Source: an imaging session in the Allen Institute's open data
# Upper-layer visual cortex signals change in a mouse that never reports it, and an eye movement can mimic the signal

This mouse had been trained to lick for water whenever a flashing picture was swapped for another. On this day it earned nothing: it missed all 349 swaps on which a lick would have paid. Its primary visual cortex marked the swaps anyway, responding two to three times as strongly to a changed picture as to a repeated one.

With almost no licking or reward in the way, the session shows what else moves this circuit. The strongest surprise is the eye. A few cells fired on most flashes of their favourite picture when the eye pointed one way, and almost never when it pointed the other. A quick eye movement between two identical flashes recruited about as many cells as a real swap. A largely separate group of cells answered the disappearance of a picture and was indifferent to swaps. And when the mouse stopped running and its pupil narrowed, flashes tended to set the tissue briefly ringing at three to four cycles a second.

## The circuit and the experiment

Primary visual cortex is the first cortical stage of vision. Excitatory cells in its upper layers, layer 2/3, combine input relayed from the eye through the thalamus with local inhibition and signals about the animal's state. They send the result to higher visual areas. Each responds to a pattern within a limited region of the retina, its receptive field.

Here 262 excitatory cells, 175 micrometres deep, were imaged 31 times a second in a 113-day-old male mouse. They carried GCaMP6f, a protein that brightens when firing lets calcium in. Below, a cell "fires" when it shows a detectable calcium event, so isolated spikes will often be missed. "Neuropil" means the glow of the axons and dendrites between cell bodies, which leaks into the cells' signals and can inflate counts of firing cells.

The mouse was head-fixed on a running disc. For an hour, one of eight photographs flashed for a quarter of a second, with half a second of grey between flashes. After about a dozen repeats it changed to another. All eight were familiar from twelve earlier sessions, so "new" here only means different from the last flash. About 4% of flashes were left out. Five minutes of grey came before and after, then ten showings of a 30-second film.

The pictures drove the cells sparsely. An average flash and its aftermath made four of the 262 fire. Although 70% of cells showed some preference among the pictures, only 41 fired on more than a tenth of the flashes of their best one. Thirteen cells supplied nearly half of the hour's summed activity.

## A change signal without a reward

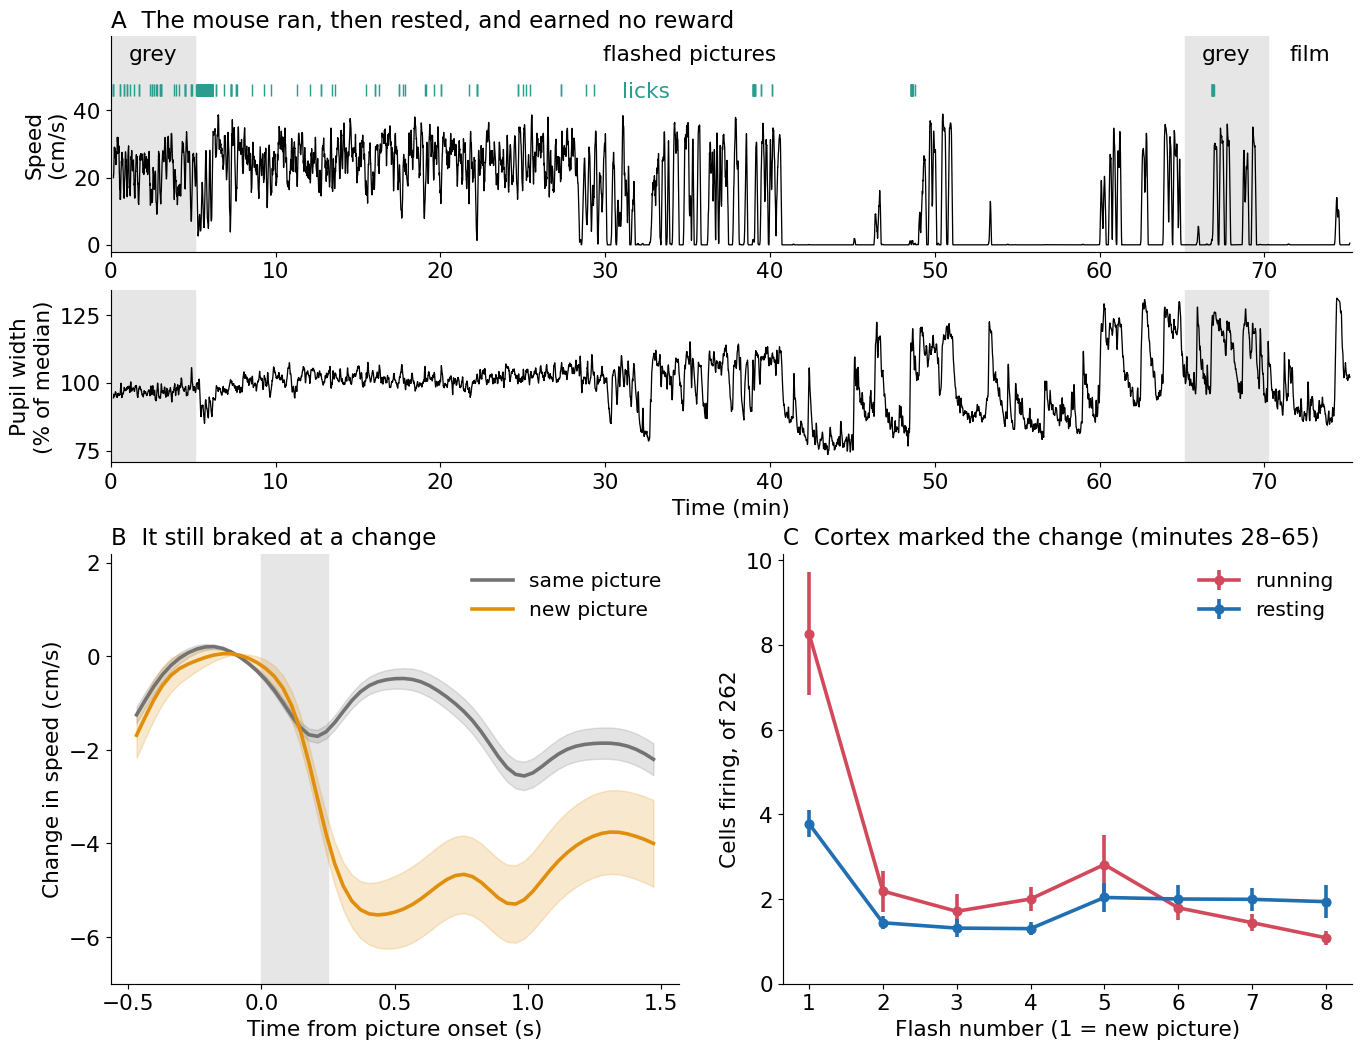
The mouse licked vigorously for five free drops at the start of the task, and seldom afterwards. It ran almost without pause for the first 28 minutes of the recording, at about 24 cm/s, and then alternated between running and resting (panel A; error bars in all figures are standard errors).

**1. The cells marked changes, and the mouse reacted to them.** During a changed picture 6.4 cells fired on average, against 2.3 during a much-repeated one. In fluorescence with the neuropil subtracted, the difference was twofold. The drop was complete by the second flash. A missing flash significantly excited no cell, but the flash after the gap recruited 5.0 cells even though the picture was the same. A longer pause thus restores about two-thirds of what repetition takes away.

That pattern suggests adaptation: the pathway carrying one picture weakens with use and largely recovers within a second or two. Hu and colleagues (2021) showed that a model with temporarily weakening synapses reproduces both neural responses and errors in this task. This session adds that the signal survives an hour without earned reward.

Running enlarged it. In the later part of the task, when both states occurred, a change recruited 8.3 cells during running and 3.8 at rest (panel C). Repeats recruited fewer than two in either state. Average fluorescence, which includes weaker responses, roughly doubled for changes and repeats alike. Running may therefore be a general amplifier that lifts the stronger responses over the detection threshold.

The changes also reached behaviour. The running mouse slowed by 5.3 cm/s within half a second of a change, against 0.8 cm/s after a repeat (panel B) and about 3 cm/s after a missing flash. The braking ranged from nothing to 12 cm/s, depending on which picture arrived. At rest, the pupil widened by 1.6% after changes and not after repeats. Of 43 later bouts of contact with the spout, 19 began between 0.75 and 2.25 seconds after a change, too late to pay, where chance predicts six. Nearly all were one or two touches, mostly made while braking, so they may not have been deliberate licks.

Larger cortical responses went with harder braking only weakly, with correlations of about 0.1 to 0.2, some short of significance. The mouse evidently registered at least some of the swaps. Why it did not work for water is unknown, and low motivation is a plausible guess.

## Cells that answer the end of a picture

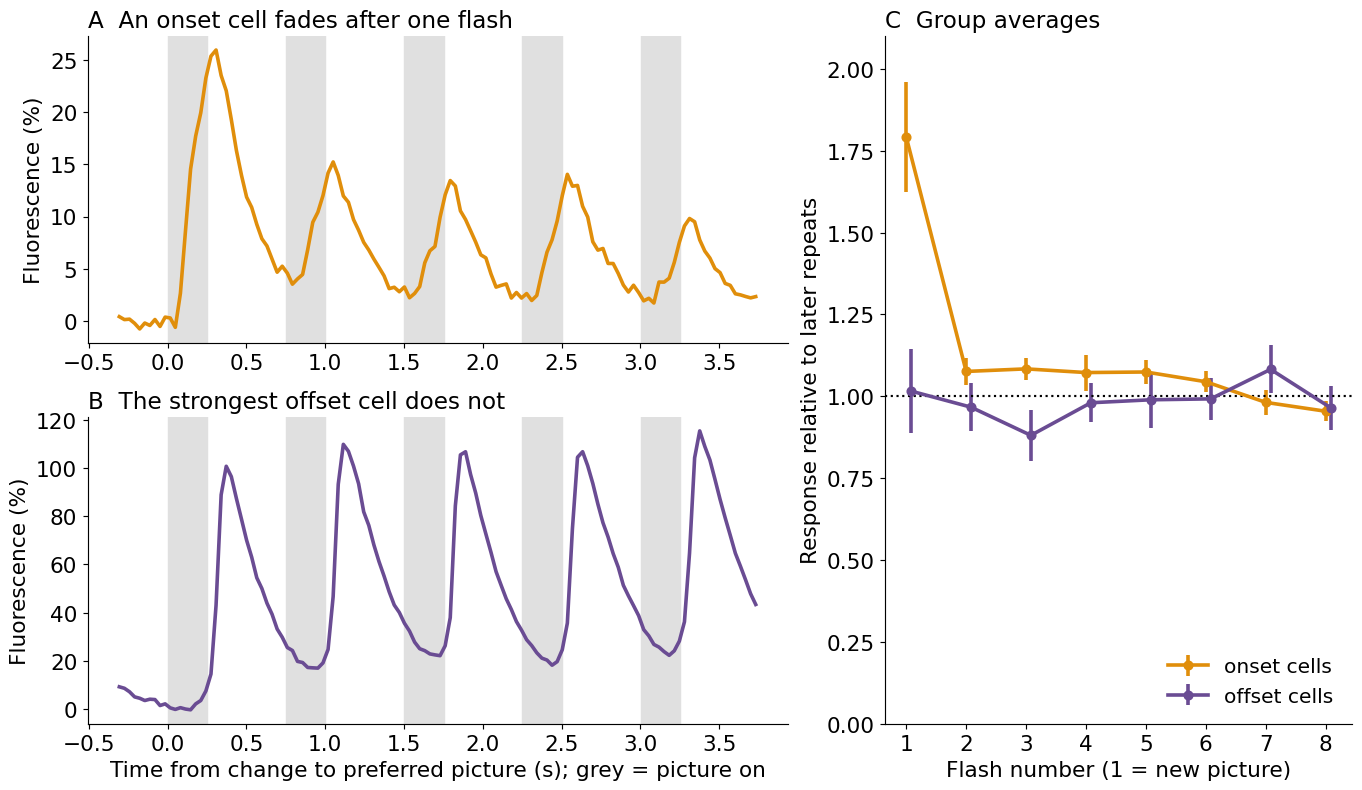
**2. Offset cells are selective for pictures but do not adapt.** Seventy-one cells brightened clearly when a picture appeared, and 31 when one vanished. Onset cells reached half their rise about 90 milliseconds after the picture came on. Offset cells did so about 60 milliseconds after it went off. Most cells of both kinds responded clearly to only one of the eight pictures. Eight cells belonged to both groups, and seven of those used different pictures for onset and offset, although slow calcium decay can hide an offset response that follows an onset response.

The most active cell in the field was an offset cell. It produced 9% of the hour's events, and these were so large that it alone supplied 24% of the summed activity. It fired after 91% of the 586 flashes of its best picture. It fired after none of the 184 omitted flashes, so it needed a real picture and was not keeping time.

The two groups treated repetition differently. Measured on trials not used to pick the cells, onset responses were 1.8 times larger on the first flash than on later repeats (95% interval 1.5 to 2.2). For offset responses, leaving out the exceptional cell, the ratio was 1.0 (0.8 to 1.3). Running raised onset responses 1.6-fold but had no consistent effect on offset responses.

The circuit thus reports each flash twice. The first report depends on recent history and locomotion, and the second is steadier. A likely source of the second is that a return to grey is itself a stimulus: dark regions brighten and bright regions darken, which suits cells tuned to the picture's negative. Rebound from inhibition is another candidate. Why these responses escape adaptation is unknown. All flashes had the same length, so a very delayed onset response cannot be strictly excluded.

## The circuit follows the eye

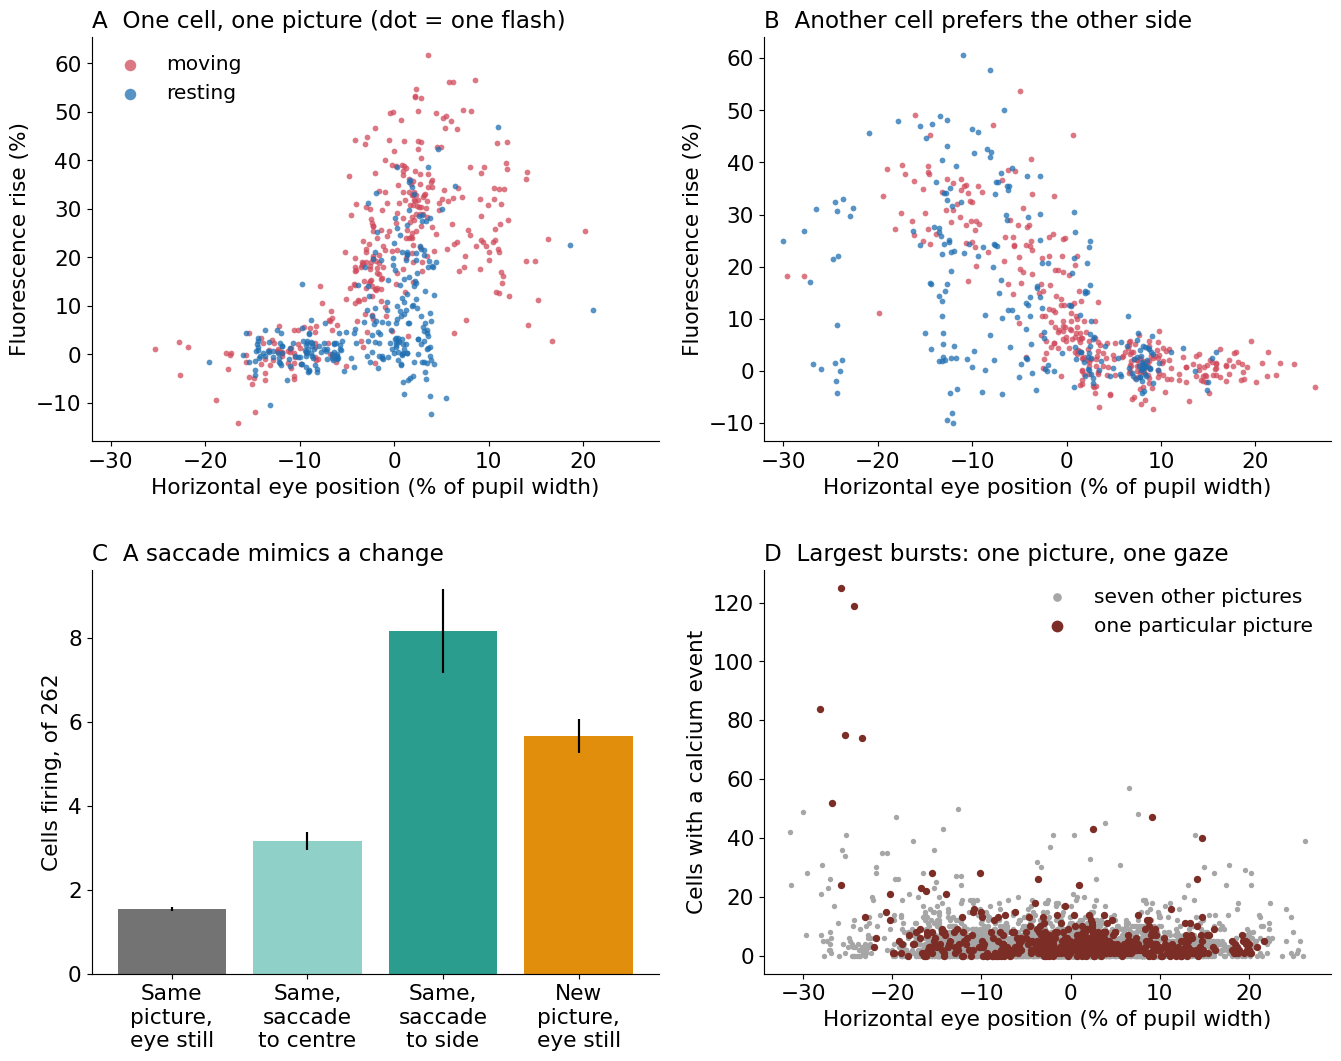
The head was fixed, but the eye made about 11 quick sideways jumps, or saccades, per minute during running and two or three per minute at rest. A typical jump moved the pupil by 15% of its own width.

**3. Eye position switches some cells on and off.** Two cells showed this most starkly. One fired on 96% of the flashes of its best picture when the eye lay in the outer quarter of its positions on one side, and on 5% on the other side (panel A). The other did the reverse, at 4% and 82% (panel B).

In 41 of the 71 onset cells, eye position improved predictions of held-out responses beyond what running, pupil size, elapsed time, repetition and brain movement could offer. The effect was very uneven. Eye position alone explained only 2% of flash-to-flash variance in the median cell, but more than 10% in 20 cells and 64% in the most sensitive. Averaged over onset cells it explained 8%, compared with 6% for running and pupil size together.

In those 20 cells the response stepped up or down from one flash to the next when the eye jumped, much as their preferred eye positions predicted (median correlation 0.72). Slow drift cannot do that. Nine preferred one side and eleven the other, which argues against a shared rise in arousal. Their dependence on eye position all but vanished during other pictures and on the grey screen.

The probable mechanism is simple geometry. Turning the eye slides the photograph across the receptive field, bringing an effective edge or texture into it or out of it. On this reading, part of what looks like unreliable firing is a faithful response to a different retinal image.

**4. A saccade makes a repeated picture look changed.** On 240 occasions the eye jumped during the grey gap between two identical flashes. The second flash then recruited 5.8 cells, against 1.5 when the eye had stayed still. A real change with a still eye recruited 5.7. By the following flash the count had fallen to 2.0, just as it does after a real change. Flashes matched for picture, eye position, speed, pupil and time, but without a saccade, also recruited only 2.0. The effect persisted, at 4.2 cells, when the brain barely moved.

The landing point mattered (panel C). Saccades to the eye's usual central range gave 3.2 cells, and saccades to the sides gave 8.2. Merely holding the eye to the side gave 1.5. The imitation was incomplete during running, when most saccades occurred: they then gave 5.3 cells and real changes 7.8.

Part of the effect may need no picture. Saccades on the plain grey screen also drove the circuit, recruiting 4.7 cells against a background of 0.7. Mouse visual cortex is known to receive a non-visual saccade signal from the pulvinar, a thalamic nucleus (Miura and Scanziani, 2022), and the screen's edges may contribute too. A quarter to half a second after a saccade, 1.9 cells still fired on grey, against 4.7 to a flash. At matching delays, this direct response was roughly half the size of the extra response to a flash.

The identity of the cells shows that the picture matters as well. Those that gained from a saccade tended to be those that gained from a swap to the same picture (correlation about 0.5). They bore little relation to the cells driven by saccades on grey (0.1).

One likely reason is that adaptation is specific to position on the retina, so a shifted picture falls on rested inputs. A boost in excitability after saccades could also favour the same cells. Either way, a downstream area that simply counted active cells would confuse the animal's own eye movements with changes in the world. The pattern across cells did somewhat better, separating the two on about two flashes in three, where guessing gives one in two.

**5. One rare view, freshly arrived, set off the largest bursts.** The five largest responses of the hour all came from the same picture with the eye turned far to the same side (panel D). That combination arose on only seven flashes, in six episodes spread over 40 minutes. It produced events in 24 to 125 cells, where the picture's usual count was three. Bright neuropil inflates these counts: with it subtracted, 12 to 32 cells stood out strongly. The pattern across cells was much the same each time (median correlation 0.77).

Every episode began with an eye movement or a swap, and that freshness mattered. Other pictures at the same eye position recruited a median of about 25 cells when the view had just arrived, and only two once it had been held. The special picture recruited about 80 on arrival, some three times as many as the others.

Some mouse lines carrying this indicator have epilepsy-like discharges (Steinmetz and colleagues, 2017), which one small imaging field cannot rule out. The link to picture and gaze points to a visual trigger, however. With so few episodes the cause is a guess. Perhaps a particularly effective feature landed on rested inputs to this patch, helped by the saccade's own drive.

## At rest the circuit rings

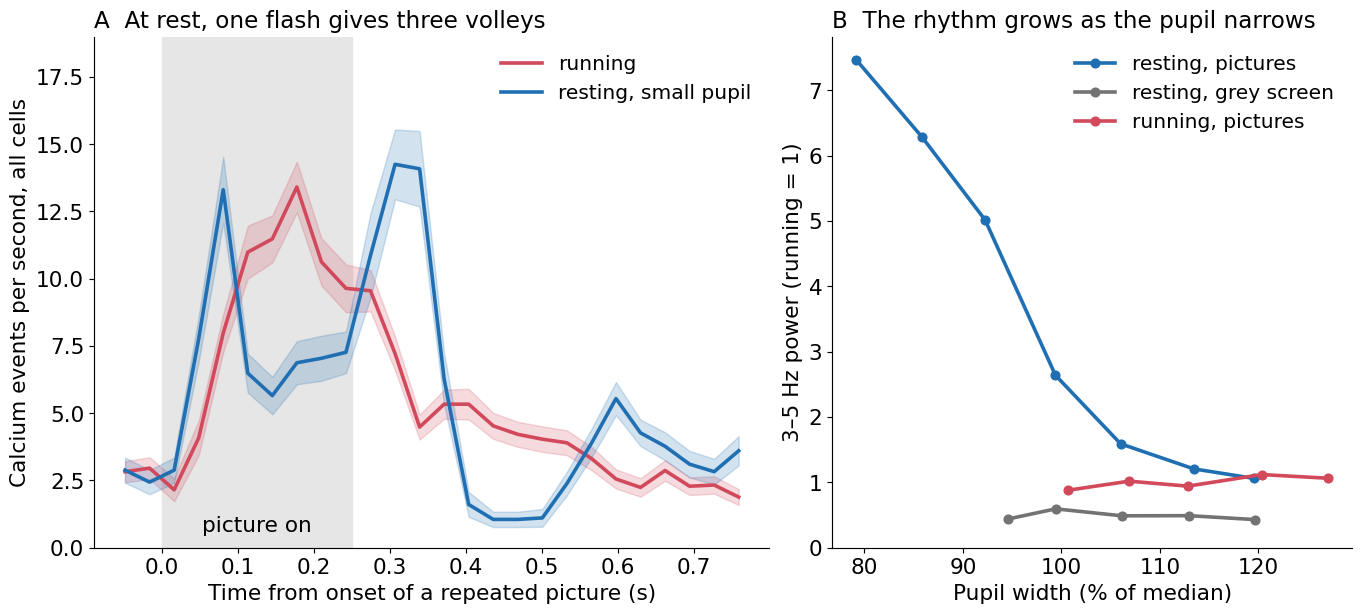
**6. A slow rhythm appears as the pupil narrows.** During running, a repeated flash evoked one broad wave of firing. At rest with a small pupil the average response had three volleys, at about 0.08, 0.32 and 0.60 seconds (panel A, which leaves out the dominant offset cell). The first two follow the picture's appearance and disappearance. The third arose with nothing happening on the screen. It followed all eight pictures but was small, with events on only about a third of flashes. Just before it the population fell nearly silent, to about one event a second, a quarter of the running rate at the same moment.

The rhythm lay mainly in the neuropil. Its power at 3 to 5 cycles a second was seven times the running level during the third of resting time with the narrowest pupil. In cell bodies, with neuropil subtracted, the rise was only 1.6-fold. Power fell steadily as the pupil widened, and a still mouse with a very wide pupil had no more than a running one (panel B). The rhythm therefore follows arousal more closely than locomotion.

Brain movement was smallest when the rhythm was strongest, so shaking does not explain it. Nor does the regular beat of the flashes alone. About 70% of the power remained after removing the average response to each picture, with the excess peaking near 3.5 cycles a second, and the continuous film also raised it to three times the running level. Yet the rhythm died away within a cycle or two and seemed to need visual drive. At similar pupil sizes it was about five times weaker on the grey screen, although the pupil never became very small there.

Other studies describe visually evoked 3 to 5 Hz oscillations in mouse visual cortex (Einstein and colleagues, 2017) and tie such rhythms to the loop between thalamus and cortex (Nestvogel and McCormick, 2022). Familiar stimuli promote a similar rhythm (Gao and colleagues, 2021). Alternating inhibition and rebound in that loop is the probable mechanism here. A quarter-second flash may be especially effective, because its start and end fall about one cycle apart.

The resting circuit still carried the pictures. Their identity could be read from single held-out flashes 87% of the time during late running and 76% at rest with a small pupil, against 12.5% by chance.

## What lasts through the session

**7. Preferences held while responses weakened.** Of the 71 onset cells, 57 preferred the same picture in the first and last 20 minutes of the task, as did 23 of the 31 offset cells. Interleaved samples from those same periods agreed for 65 and 27 cells, so real change was modest. Some of it may reflect the shift from running to rest.

Strength was less stable. With the mouse running and the eye central, onset responses were about 30% smaller late in the task than early, and most of the fall came in the first 20 minutes. Baseline brightness fell by only about 1% in the median cell and did not predict which cells weakened. The decline was not confined to the pictures. On the grey screen, cells fired about half as often during running after the task as before it, and saccades recruited half as many. Slow habituation to the pictures may contribute, but a general change in the animal's state or a small shift of focus could also explain it.

**8. The film woke different cells.** The end of the flashes brought no rebound of activity. The start of the film, five minutes later, produced events in 170 cells within a second, though only about 15 stood out strongly with neuropil subtracted. Later showings, which followed on without a grey gap, opened with events in only 11 to 37. Comparing resting periods alone, cells averaged 4.2 events a minute during the film, 1.4 during the pictures and 0.8 on grey. Whatever had weakened the picture responses, the tissue could still be driven hard.

A cell's activity in the last five minutes of pictures said almost nothing about its activity in the film (correlation 0.06, against 0.56 between successive stretches of pictures). Of 47 cells that followed the film reliably, only eight were onset or offset cells, where chance would give 17. Cells are found by their activity, which can exaggerate such a separation. Still, many cells that looked nearly silent for an hour were capable of strong, repeatable responses. Motion and a much wider range of patterns probably supplied the features they needed. Lesser familiarity may also have helped.

## What this adds up to

In this one patch of one mouse, layer 2/3 behaved as a sparse detector of what had just changed on the retina. Its onset cells responded most after a swap, a pause or an eye movement, even though no reward followed. Its offset cells gave a steadier account of which picture had just gone, and as arousal fell the activity broke from one wave into brief rhythmic volleys. The mechanisms offered are inferences, since nothing was manipulated. The open question is how later stages, in a mouse that is working for its water, tell a changed picture from a moved eye.

